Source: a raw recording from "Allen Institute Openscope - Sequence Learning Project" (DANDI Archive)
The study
Head-fixed mice on a running wheel passively watch three 2 s greyscale natural movie clips (A, B, C) while a multi-plane two-photon microscope images four visual cortical areas at two depths each. Random-order sessions come before and after training sessions, in which A-B-C repeats for 50 min, then 20 min of random order. The project asks whether cortical neurons come to predict a learned sequence, and whether this is common to several areas.

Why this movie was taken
It is one excerpt of many, not chosen for its content, and may be uneventful. Awake female mouse 686385 (161 days; Cux2-CreERT2;Camk2a-tTA;Ai93), one earlier A-B-C session on record, 15 min into training, repeats 148-158 of 500. Primary visual cortex, 275 µm deep. GCaMP6f in upper-layer excitatory neurons brightens when a cell fires. Left: fluorescence. Right: dF/F against each pixel's median in this clip, 0 (black) to +33% (white); flickering speckle is noise. 142 frames, 0-59.26 s, about 0.42 s each (4 raw frames averaged), 1.21 µm per pixel; motion-corrected, cropped, smoothed. Clips run back to back: A starts at 2.7 s and about every 6 s after, B and C 2 s and 4 s later. Running speed is 0 throughout. Averaging blurs fast timing, and steadily bright cells vanish on the right.

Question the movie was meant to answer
Which cells, if any, change in brightness, when, and does this relate to the clips?

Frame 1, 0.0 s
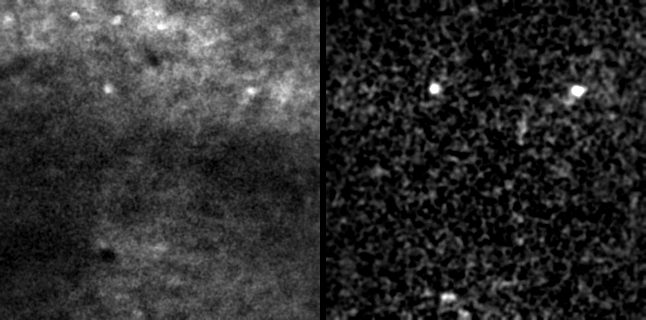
This is upper-layer primary visual cortex, where Cux2-lineage excitatory neurons receive visual drive from thalamus and layer 4 along with local and feedback input from other cortical areas, all shaped by inhibitory cells not labelled here. When a neuron fires, calcium enters and GCaMP6f brightens within a fraction of a second, then fades more slowly, so each signal reports recent spiking. Upper-layer firing is typically sparse and selective. The experiment asks whether repeated A-B-C makes cells respond to a clip's features or anticipate what follows; a recurring response at one clip phase would suggest stimulus locking, but in fixed order cannot by itself separate the two.

The mouse is stationary, and by the clip timing B is about 1.3 s in. Most of the population is quiet: two well-separated, soma-sized spots exceed their clip medians strongly, probably neurons that have just fired, with two weaker ones at the tissue's lower edge. A faint streak between them may be an active process, or noise. Several bright spots in the fluorescence have no dF/F counterpart, so they sit near their usual level. Diffuse glow is mostly neuropil; the small dark gaps are probably vessels, and the broad dim zone possibly a shadow from vessels above. One frame cannot link either cell to B.

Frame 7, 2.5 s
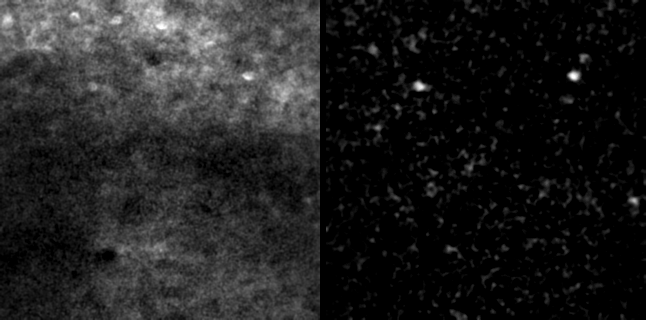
As the movie passes from late B into C (from about 0.7 s), the active set turns over almost completely, with different neurons firing in relay rather than the same ones staying on. The isolated cell on the left falls close to baseline within about 0.4 s, consistent with a brief burst and fast GCaMP6f decay. On the right, the active cell is joined by a touching neighbour, which outlasts it.

During C, several cells strung over roughly 100 µm take turns. The one farthest into the brighter tissue is on by 1.3 s and peaks at 1.7 s, with another at the far end of the string, at the edge of the dim zone. A cell between earlier ones comes on at 2.1 s and persists to 2.5 s, while one far away near the lower edge fires only at 2.1 s; by 2.5 s a new cell lights beside the now-silent left one. Because the order jumps back and forth and spots overlap in time, this is not a travelling wave. Probably each neuron prefers different features in the changing clip, perhaps with shared local input, but spontaneous firing would look similar. The late-C cells cannot yet be called anticipatory of A. The earlier streak did not persist, so it gives no support for a process.

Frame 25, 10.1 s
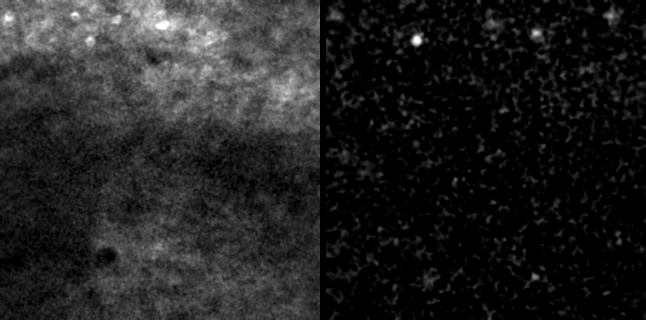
Sparse firing passes to different neurons in each clip, but the first signs of repetition appear. Both late-C cells are silent by 3.8 s, about 1 s into A, when the population is almost quiet. At the A-to-B boundary two neurons fire strongly together at 4.6 s, one in the brightest tissue and one beyond the dim zone; the frame straddles B's onset, so late-A drive, B drive and anticipation cannot be separated. At 5.0 s the first is still strong, two other bright-tissue cells have joined, and one of these is the neuron that peaked in the previous C, so that cell is not tied to one clip.

At 5.9-6.3 s, late in B, the lower-edge neuron that was weakly active at 0.0 s, at much the same phase of B, is active again, a hint of B drive. A new group then spans the change from B to C (6.7-7.1 s), its brightest member near the edge of the dim zone, and a cell at that zone's left end fires in the second half of C (8.0-8.4 s).

A neuron near the small dark gap comes on at 8.8 s, just as A restarts, lasts about 0.8 s and is silent at 10.1 s. By then, 1.3 s into A, two cells in the brightest tissue are active, one strongly and one weakly.

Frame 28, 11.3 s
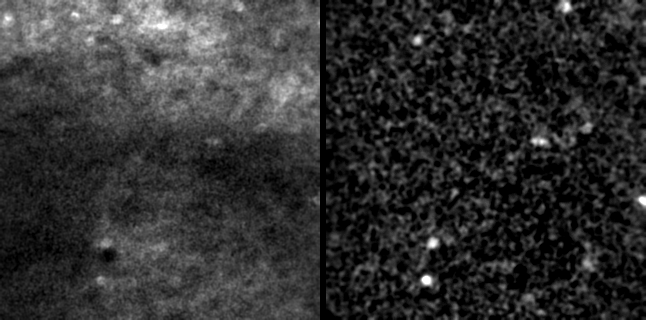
Activity passes from late-A cells to a new set early in B, and two neurons that fired earlier fire again. The strong late-A cell in the brighter tissue peaks at 10.5 s and then fades over about 0.8 s. This is slower than the first cell's decay, probably because of a longer burst or a larger calcium load. Its neighbour, weak at 10.5 s and bright at 10.9 s, is the same neuron that fired across the previous A-to-B boundary at 4.6-5.0 s, so a response locked to that point in the sequence is now plausible. Late-A drive, B drive and anticipation all remain open, because averaging blurs the boundary.

The cell beside the small dark gap, probably a vessel, is the one that fired at A's onset 8.8 s. It switches on again at 10.5 s, peaks at 10.9 s and is still active at 11.3 s. Two bursts at different phases of the sequence suggest that it answers more than one feature, or fires partly on its own.

At 11.3 s several scattered cells join, including one across the gap and weaker signals in the dim zone. Faint dF/F also rises across the field, perhaps B-driven neuropil input, though a small focus or brightness shift could do the same.

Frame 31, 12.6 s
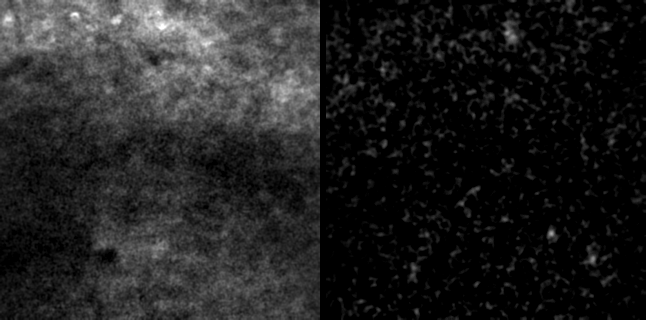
The B response broadens and then collapses before C is due at about 12.7 s. Around 11.8 s, some 1.1 s into B, scattered neurons deeper in the dim zone and one in the brighter tissue join in, while the two cells flanking the presumed vessel are already fading; both are silent by 12.2 s. One newcomer outlasts the rest: it appears at 11.8 s, peaks at 12.2 s with little else active, and is only a weak residue at 12.6 s. This probably reflects a brief burst to a mid-to-late B feature, although at a similar phase of the previous B (6.3 s) only weak signals were present, so reliable locking is not shown.

Field-wide dF/F peaks near 11.8 s and falls sharply by 12.6 s. Waning neuropil input and inhibition could contribute, but so broad a drop could also be a focus or brightness shift, which would exaggerate that last cell's decay. No cell visibly ramps up ahead of C.

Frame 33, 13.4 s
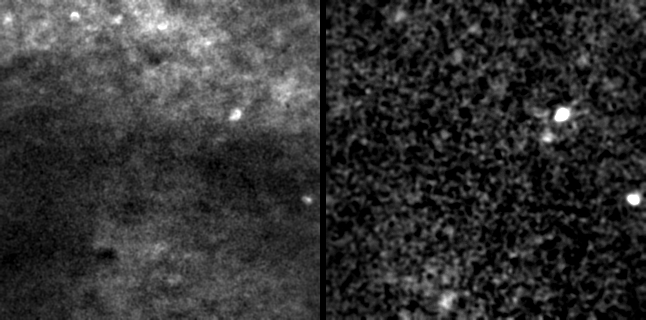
C brings a sharp, sparse response: after near-silence at 12.6 s, three widely separated neurons are active by 13.0 s, about 0.3 s after C should begin. None was visibly ramping beforehand, which fits drive from C's opening better than anticipation, although averaging hides the exact onset. The cell at the boundary of the dim zone is the neuron that fired around the previous change from B to C (6.7-7.6 s). There it started before C, so it may answer features on both sides of the change, or spontaneous firing may contribute.

The time courses differ. The cell in the bright tissue, already visible in raw fluorescence before it fired, is nearly back to baseline by 13.4 s, probably after a short burst. The boundary cell and the one farther into the dim zone brighten further in fluorescence, so they are probably still spiking or accumulating calcium. The weaker neighbour that joins the boundary cell is a neuron that also fired in the first C, at 1.7 s, the same part of the clip, which favours C drive. A diffuse focus near the lower edge may be a cell slightly out of focus. Faint extensions beside the boundary cell may be dendrites, or noise.

Field-wide dF/F rises again, possibly C-driven neuropil input, but a brightness shift remains possible.

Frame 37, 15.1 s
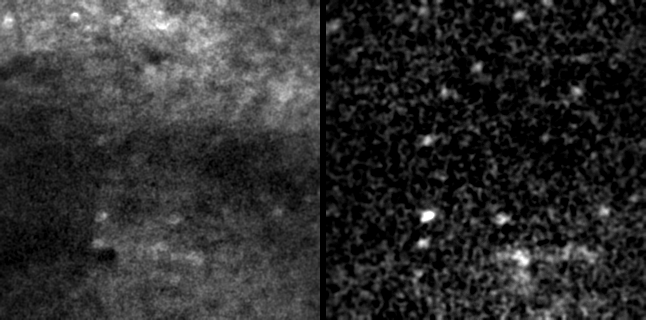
V1 passes its sparse activity from early-C neurons to a different set around the C-to-A boundary. The boundary cell and the one farther into the dim zone are already dimmer at 13.9 s and fade over roughly a second, so their main firing probably ended by then and GCaMP6f is clearing, perhaps with a few late spikes.

A cell bordering the lower dark gap, probably a vessel, starts by 14.3 s, about 0.4 s before A is due, and peaks at 14.7 s. Two others, one just below the upper gap and one in the tissue beyond the dim zone, appear at 14.7 s, but that frame straddles the boundary, so C and A drive cannot be separated. By 15.1 s all three have weakened, while a neighbour of the first fires strongly, plausibly an A response.

The early starter fits late-C drive, anticipation or spontaneous firing; recurrence near 20.3 s would favour sequence locking. A patchy band of dF/F at 15.1 s may be neuropil or processes, but its alignment with the scan lines also suggests brief tissue movement.

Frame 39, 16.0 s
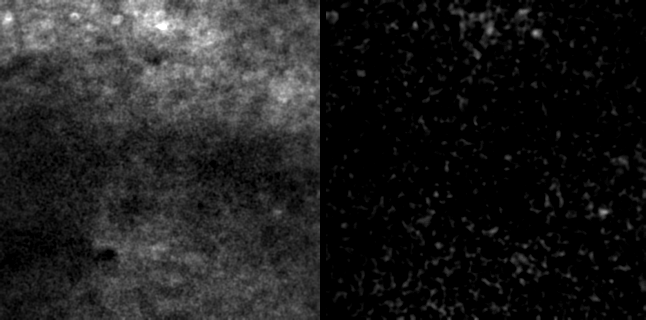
V1's early-A response hands over to a last few cells and then largely shuts down by about 1.3 s into A. The strongly firing neighbour of the early starter is clearly dimmer by 15.6 s and silent at 16.0 s. Meanwhile an isolated cell beyond the dim zone, faint at 15.1 s, peaks at 15.6 s, visible in raw fluorescence too, and leaves only a weak residue, consistent with a short burst to a slightly later feature of A.

One weak signal in the brightest tissue at 16.0 s matters more than its size suggests: it is the same neuron that was weakly active at 10.1 s, at the same phase of the previous A. Two repeats make a late-A response plausible.

The patchy band disappears by 15.6 s, supporting brief movement, but a soma-sized focus within it persists, so that part was probably a real cell. Another nearby cell appears only at 15.6 s.

The quiet otherwise resembles 3.8 s, also about 1 s into A, hinting at a recurring lull, although a strong cell was active at 10.1 s. Inhibition and weaker drive could explain it, but dF/F falls across the whole field, so a focus or brightness shift may be hiding weak activity.

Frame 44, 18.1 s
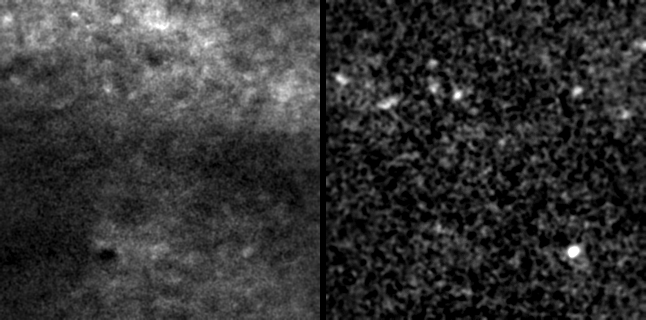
V1's quiet late-A state is broken by one strong burst, and mid-B then brings back neurons seen in B before. A neuron in the brightest tissue flares at 16.4 s, also in raw fluorescence, and has largely faded by 16.8 s as B opens, so the late-A lull is not complete silence. It is not the weak late-A neuron of 10.1 and 16.0 s.

Early B stays sparse: a neuron at the edge of the dim zone fires at 17.2 s, leaving a residue at 17.7 s. The neuron that fired across the last two A-to-B boundaries stays nearly silent here, as do the cells beside the presumed vessel, so any drive at that point is unreliable.

By 17.7 s two cells begin weakly. One, beyond the dim zone, becomes the strongest at 18.1 s, probably through continued spiking. The other is the isolated cell of 0.0 s. At 18.1 s its then partner on the right is active too, so both strong neurons of 0.0 s return at the same 1.3 s into B, though more weakly. This favours drive by B's content, with a variable response size.

Field-wide dF/F also rises, about 1.4 s into B versus 1.1 s last time. Recurring B-driven neuropil input is plausible, but a focus or brightness shift remains possible.

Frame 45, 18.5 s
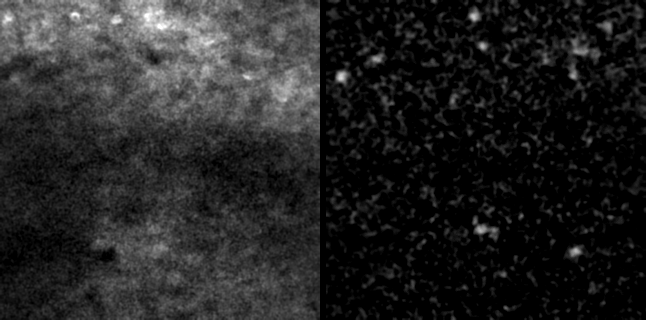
V1 swaps most of its mid-B neurons for a new set about 1.8 s into B, just before C is due at 18.7 s. The strong cell beyond the dim zone is much dimmer and its spot in raw fluorescence has nearly gone, so its burst has probably ended and GCaMP6f is clearing. Most of the mid-B cells in the brighter tissue have faded, but one at its far left stays active.

Several cells there are new, one also brighter in raw fluorescence, and a touching pair beyond the dim zone appears from background. Late-B drive, anticipation of C or spontaneous firing could each explain them, and averaging may blur the boundary.

Field-wide dF/F again drops sharply late in B, as at 12.6 s. This repetition makes a B-locked neuropil signal somewhat more plausible, though two repeats are few and a brightness shift is not excluded. Newcomers appearing against this falling background are probably genuinely firing.

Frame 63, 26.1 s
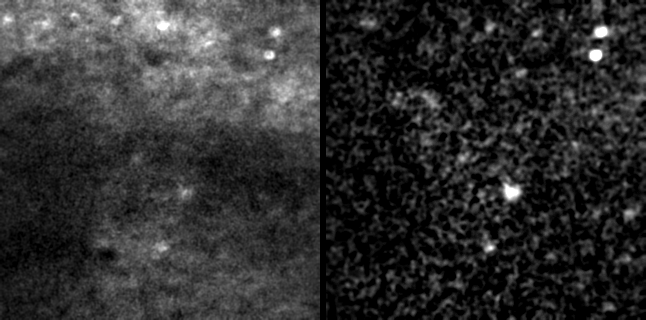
V1 keeps changing its sparse active set through C, A, B and the next C, but several members now repeat at the same point of the sequence. The far-left cell that began in mid-B peaks strongly just after C opens (18.9 s), together with the C neuron that peaked at 1.7 s. An elongated focus at the edge of the dim zone, probably a soma with a process or touching neighbours, is active at 19.8 s, in mid-C.

A cell beyond the dim zone glows faintly just after A begins (21.0 s); it is the neuron of 15.6 s, an A response repeated weakly, while the early-A neighbour beside the lower gap does not recur. The bright-tissue cell that fires at 22.3 s, weak at 21.9 s, is the late-A neuron of 10.1 and 16.0 s, not the one that flared at 16.4 s. Three consecutive late-A responses make locking to that part of the clip likely. In B, the strong neuron of 12.2 s fires again at 24.0 s, also at a matching phase.

Two adjacent bright-tissue cells start by 25.6 s, and with one in the dim zone are strong at 26.1 s, mid-C, in raw fluorescence too. The dim-zone cell was weak in B at 23.5 s. Field-wide dF/F, raised by 23.5 s, stays high into C, weakening the idea of a purely B-driven neuropil signal.

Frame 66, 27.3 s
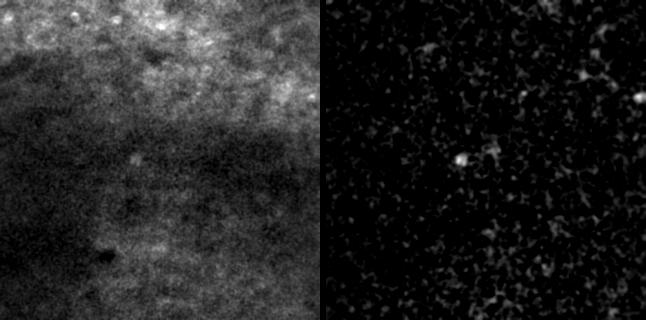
V1 passes its activity from the mid-C cells to brief firing around A's onset, due at about 26.7 s. The three mid-C neurons decay at different rates. The upper cell of the bright-tissue pair is already weak by 26.5 s, while its partner and the dim-zone cell fade over about a second, probably because they held more calcium or fired slightly longer.

At 26.9 s two bright-tissue neurons appear without a visible ramp and are gone by 27.3 s, which fits short bursts to A's opening. One, just below the upper dark gap, is the neuron that fired at 14.7 s, also as A replaced C. It did not fire visibly at the onset between, so this is at best an unreliable response to the C-to-A change. The early starter beside the lower gap does not recur, weakening sequence locking for it.

By 27.3 s a different dim-zone cell, also brighter in raw fluorescence, and one at the tissue's right edge are active. Field-wide dF/F falls before A begins, so its drops are not confined to late B.

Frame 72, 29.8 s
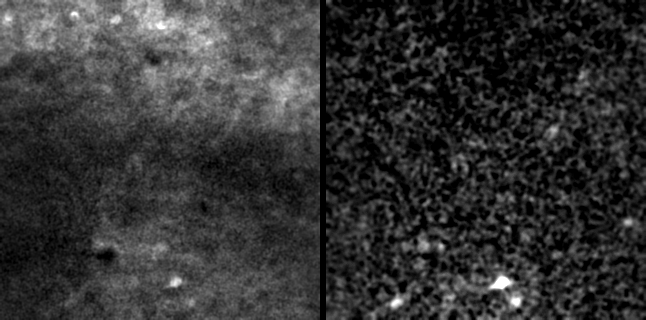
V1 recruits a strong late-A group in the bright tissue, falls nearly silent in early B, then restarts elsewhere. The dim-zone cell peaks at 27.7 s and is almost gone by 28.2 s, a brief burst. Four bright-tissue neurons are then strongly active together at 28.2 s, about 1.5 s into A; one had been rising since 27.3-27.7 s and alone stays strong at 28.6 s. Another is the neuron of 10.1, 16.0 and 22.3 s, now in its fourth consecutive late-A response, which spontaneous firing would hardly produce. The rest of the group was not strong in those earlier repeats, so recruitment around it varies.

A cell weak at 28.6 s and strong at 29.0 s is the neuron that spanned the A-to-B boundary at 4.6-5.0 and 10.5-10.9 s. Its third appearance there supports sequence locking, although it skipped the boundaries at 16.8 and 22.8 s. Late-A drive, B drive and anticipation all stay open.

After near-silence at 29.4 s, three neurons near the lower edge fire at 29.8 s. Field-wide dF/F jumps too, again about 1 s into B, partly restoring the case for B-linked neuropil. A small dark gap beyond the dim zone looks sharper at the same time, but the tissue's overall texture hardly changes, giving little support for a focus shift.

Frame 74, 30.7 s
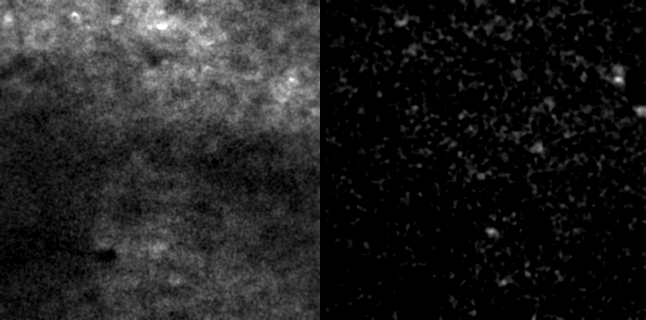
V1 ends its mid-B response by handing over from lower-edge neurons to other cells as B gives way to C (due at about 30.7 s). The strongest lower-edge neuron is clearly dimmer by 30.3 s and only a weak residue at 30.7 s, while its two companions have gone by 30.3 s, consistent with short bursts followed by GCaMP6f decay. A further lower-edge cell is weakly active at 30.3 s: it is the neuron of 0.0 and 5.9-6.3 s, again in the later part of B, which favours B drive with a variable response.

At 30.3 s a neuron beyond the dim zone appears and a weakly active one near the right edge peaks, probably driven by mid-to-late B; the first then fades and the second disappears. A bright-tissue cell at the right edge spans the boundary, and a neighbour appears at 30.7 s, in raw fluorescence too. C's opening could drive this newcomer, but late-B drive and anticipation remain possible.

Field-wide dF/F collapses near B's end again, favouring recurring neuropil input slightly, though the 26.1 s exception stands. The small dark gap has already faded at 30.3 s while dF/F is still raised, so the suspected focus shift does not track that signal well.

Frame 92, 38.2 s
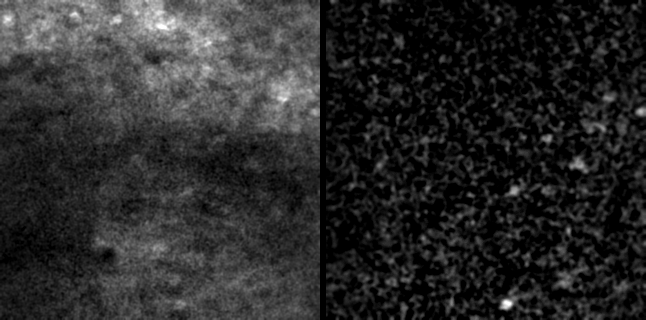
V1 goes on switching its active neurons, yet the sequence-locked ones return. The right-edge cell that spanned C's onset stays strong through 31.1-31.9 s and is weakly active at 38.2 s, late in the next C. C drive is plausible, but it is silent at 37.0 s, just after that C opens.

A bright-tissue neuron fires early in A (33.2 s). At 34.0 s the late-A neuron responds again, weakly, for the fifth A in a row, with one member of the 28.2 s group beside it; another neuron fires strongly at A's end (34.5 s). The A-to-B boundary neuron then fires strongly at 34.9-35.3 s, its fourth appearance there. By 35.7 s, 1 s into B, several scattered cells are active, the brightest being the lower-edge neuron of 0.0, 5.9-6.3 and 30.3 s, so B drive is now likely for it.

The three-cell response of 13.0 s does not recur at 37.0 s, weakening locking to C's opening. But at 37.4 s, 0.6 s into C, two neurons at and within the dim zone fire strongly, and both had fired in earlier Cs: one at 1.7 and 13.4 s, the other at 26.1 s. The latter fades by 38.2 s. These repeats favour C drive, with misses. Field-wide dF/F peaks in B again, but is also raised at 33.2 and 37.4-38.2 s, so it is not B-specific.

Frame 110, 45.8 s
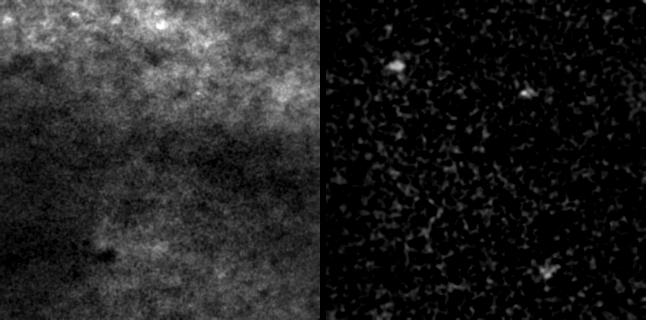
V1 falls nearly silent early in A, then restarts with different neurons in each clip. The late-C cells, including the right-edge one, are off by 39.5 s. At 39.9-40.3 s the late-A neuron responds weakly for the sixth A in succession, when little else is active. At 40.8 s, as B opens, only diffuse patches appear, more like neuropil than somata, and the A-to-B boundary neuron gives at most a trace. By 42.0 s, about 1.3 s into B, one neuron at the edge of the dim zone fires very strongly, in raw fluorescence too; a weaker signal at that site appeared in B at 11.3 s. The lower-edge B neuron is absent and field-wide dF/F is modest, so B responses are unreliable.

A cell beyond the dim zone fires early in C (43.3 s), another in the bright tissue at 43.7 s. The right-edge cell is silent at its late-C phase (44.1-44.6 s), so its preference is not reliable. At 44.6 s, near A's onset, the bright-tissue neuron that fired early in A at 33.2 s comes on weakly and stays active to 45.8 s; late-C drive, A drive and anticipation all fit its start. Two others join by 45.8 s, and three cells about 1.1 s into A argue against a consistent A lull.

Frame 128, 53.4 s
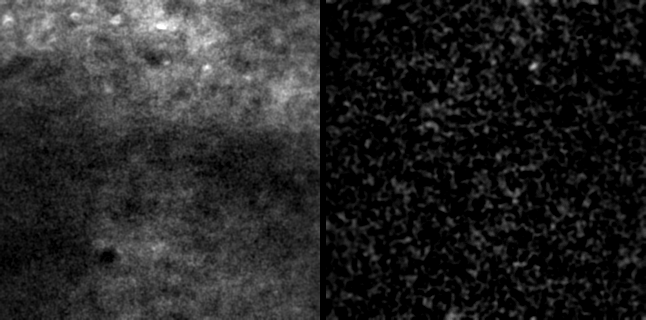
V1 opens this stretch with its strongest sequence-locked response: at 46.2 s, 1.5 s into A, the late-A neuron fires strongly again beside a bright partner from the 28.2 s group, with another member of that group weaker. All fade by 47.1 s, and V1 stays nearly silent through B. The A-to-B boundary neuron and the B neuron of 42.0 s are not clearly active, so strong responses are skipped in some repeats.

In C, a bright-tissue neuron and one beyond the dim zone fire at 49.6 s. The first returns to baseline by 50.0 s and then fires a second, stronger burst at 50.9 s, as A begins, so this is new drive rather than a continued C response; A's opening and anticipation both fit. Beyond the dim zone a different pair is active by 51.3 s, one of which is strong again at 52.1 s.

At 52.1 s, 1.4 s into A, the late-A neuron and its bright partner flare together once more, the eighth consecutive A for the first. A third bright-tissue neuron follows at 52.5 s, at A's end, where it also fired at 34.5 s. All are off by 53.4 s, in early B, but a small cell persists. Field-wide dF/F is highest at A's onset, further evidence against B-specific neuropil input.

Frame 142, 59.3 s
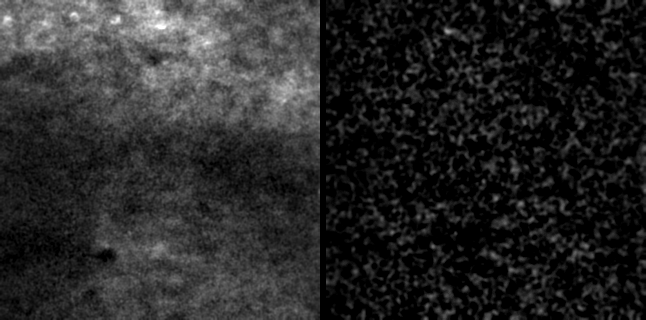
V1 fires sparsely through B and C, repeats its late-A and A-to-B responses, and falls nearly silent by 0.5 s into B. The isolated left neuron of 0.0 and 18.1 s fires at 53.8 s, again about 1 s into B, and the small cell left from early B is gone by 54.2 s. The neuron at 55.5 s, 0.8 s into C and visible in raw fluorescence, is the lower member of the pair that was strong in C at 26.1 s, so C drive is plausible for it too.

One neuron beyond the dim zone is weak at 57.2 s, just after A begins, and strong at 58.4 s, so A probably drove further spiking. A second, which fired in the previous A at 51.3-52.1 s, joins from 58.0 s. The late-A neuron also fires at 58.0-58.4 s, its ninth A in a row. At 58.8 s the A-to-B boundary neuron flares strongly, for the fifth time in ten boundaries, with a few other cells; by 59.3 s nearly all are silent.

Field-wide dF/F peaks in C this time but is again lower in late A. Across the repeats it is usually lowest in late A and highest in mid-B, so it follows the clips loosely. The locked neurons brighten against that dip. Visual drive explains them well; nothing here shows anticipation.

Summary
Upper-layer excitatory neurons in V1 respond to visual input, probably shaped by local inhibition, with sparse firing that GCaMP6f reports as brief brightening. Over about ten A-B-C repeats in a stationary mouse, a few scattered neurons were active at a time, and the set usually changed within 0.4-1.5 s. Within this turnover, some neurons returned at the same point of the sequence. One in the brightest tissue fired 1.1-1.6 s into A in nine consecutive repeats (10.1 to 58.4 s), most strongly at 22.3, 28.2, 46.2, 52.1 and 58.0 s, often with a bright partner. Another fired across the A-to-B boundary in five of ten repeats (4.6, 10.9, 29.0, 34.9, 58.8 s). Less regular repeaters included a lower-edge B neuron (0.0, 6.3, 30.3, 35.7 s), a B pair (0.0, 18.1 s) and several C neurons (1.7, 13.4, 26.1, 37.4, 55.5 s). Between responses the population fell almost silent, as at 12.6, 29.4, 48.3 and 59.3 s. Bursts faded at different rates, probably reflecting spike number and calcium load.

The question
The movie answers most of this. Individual neurons brighten briefly, and some do so in relation to the clips. Of 74 sites with a clear event, 12 had activity that correlated above 0.2 between repeats at the true 6 s period, against none at seven false periods. Most other sites fired once or irregularly, and even locked cells skipped repeats or changed strength. In mouse V1, time-locked episodes with variable gain are known for repeated natural movies (PMC8397750). Visual drive is therefore the simplest explanation. Anticipation is not shown: the boundary neuron sometimes began in the frame straddling A's end, but averaging hides the order, and fixed order cannot separate late-A drive from a prediction of B. Early starters at 10.5 and 14.3 s did not recur at those phases.

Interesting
1. The A-to-B boundary neuron fired strongly or barely at all, with no running to explain it. Arousal, gaze or adaptation could set its gain, or it could signal the expected change. I am confident of the skipping, unsure of its cause. Compare it with pupil and eye position over all 500 repeats, and test whether it fires at A's end when another clip or grey follows.

2. Field-wide brightness followed the clips, lowest in late A and highest in mid-B on average, without running. Clip-driven neuropil is likely, but screen light reaching the detector could contribute. I am fairly sure of the locking, unsure of its cause. Compare the darkest vessels with tissue, and image with the screen on but the laser blocked.

3. Neighbouring neurons sometimes fired together or in succession (1.7-2.5, 26.1, 28.2 s), but across the clip sites within 30 µm were not more correlated than time-shifted traces, so shared local input is unproven. A longer recording with separated cells and neuropil would test it. The steadily bright somata near the upper edge are not all silent: one fired at 13.0 s. They may simply express more indicator; z-stacks for nuclear filling would help.

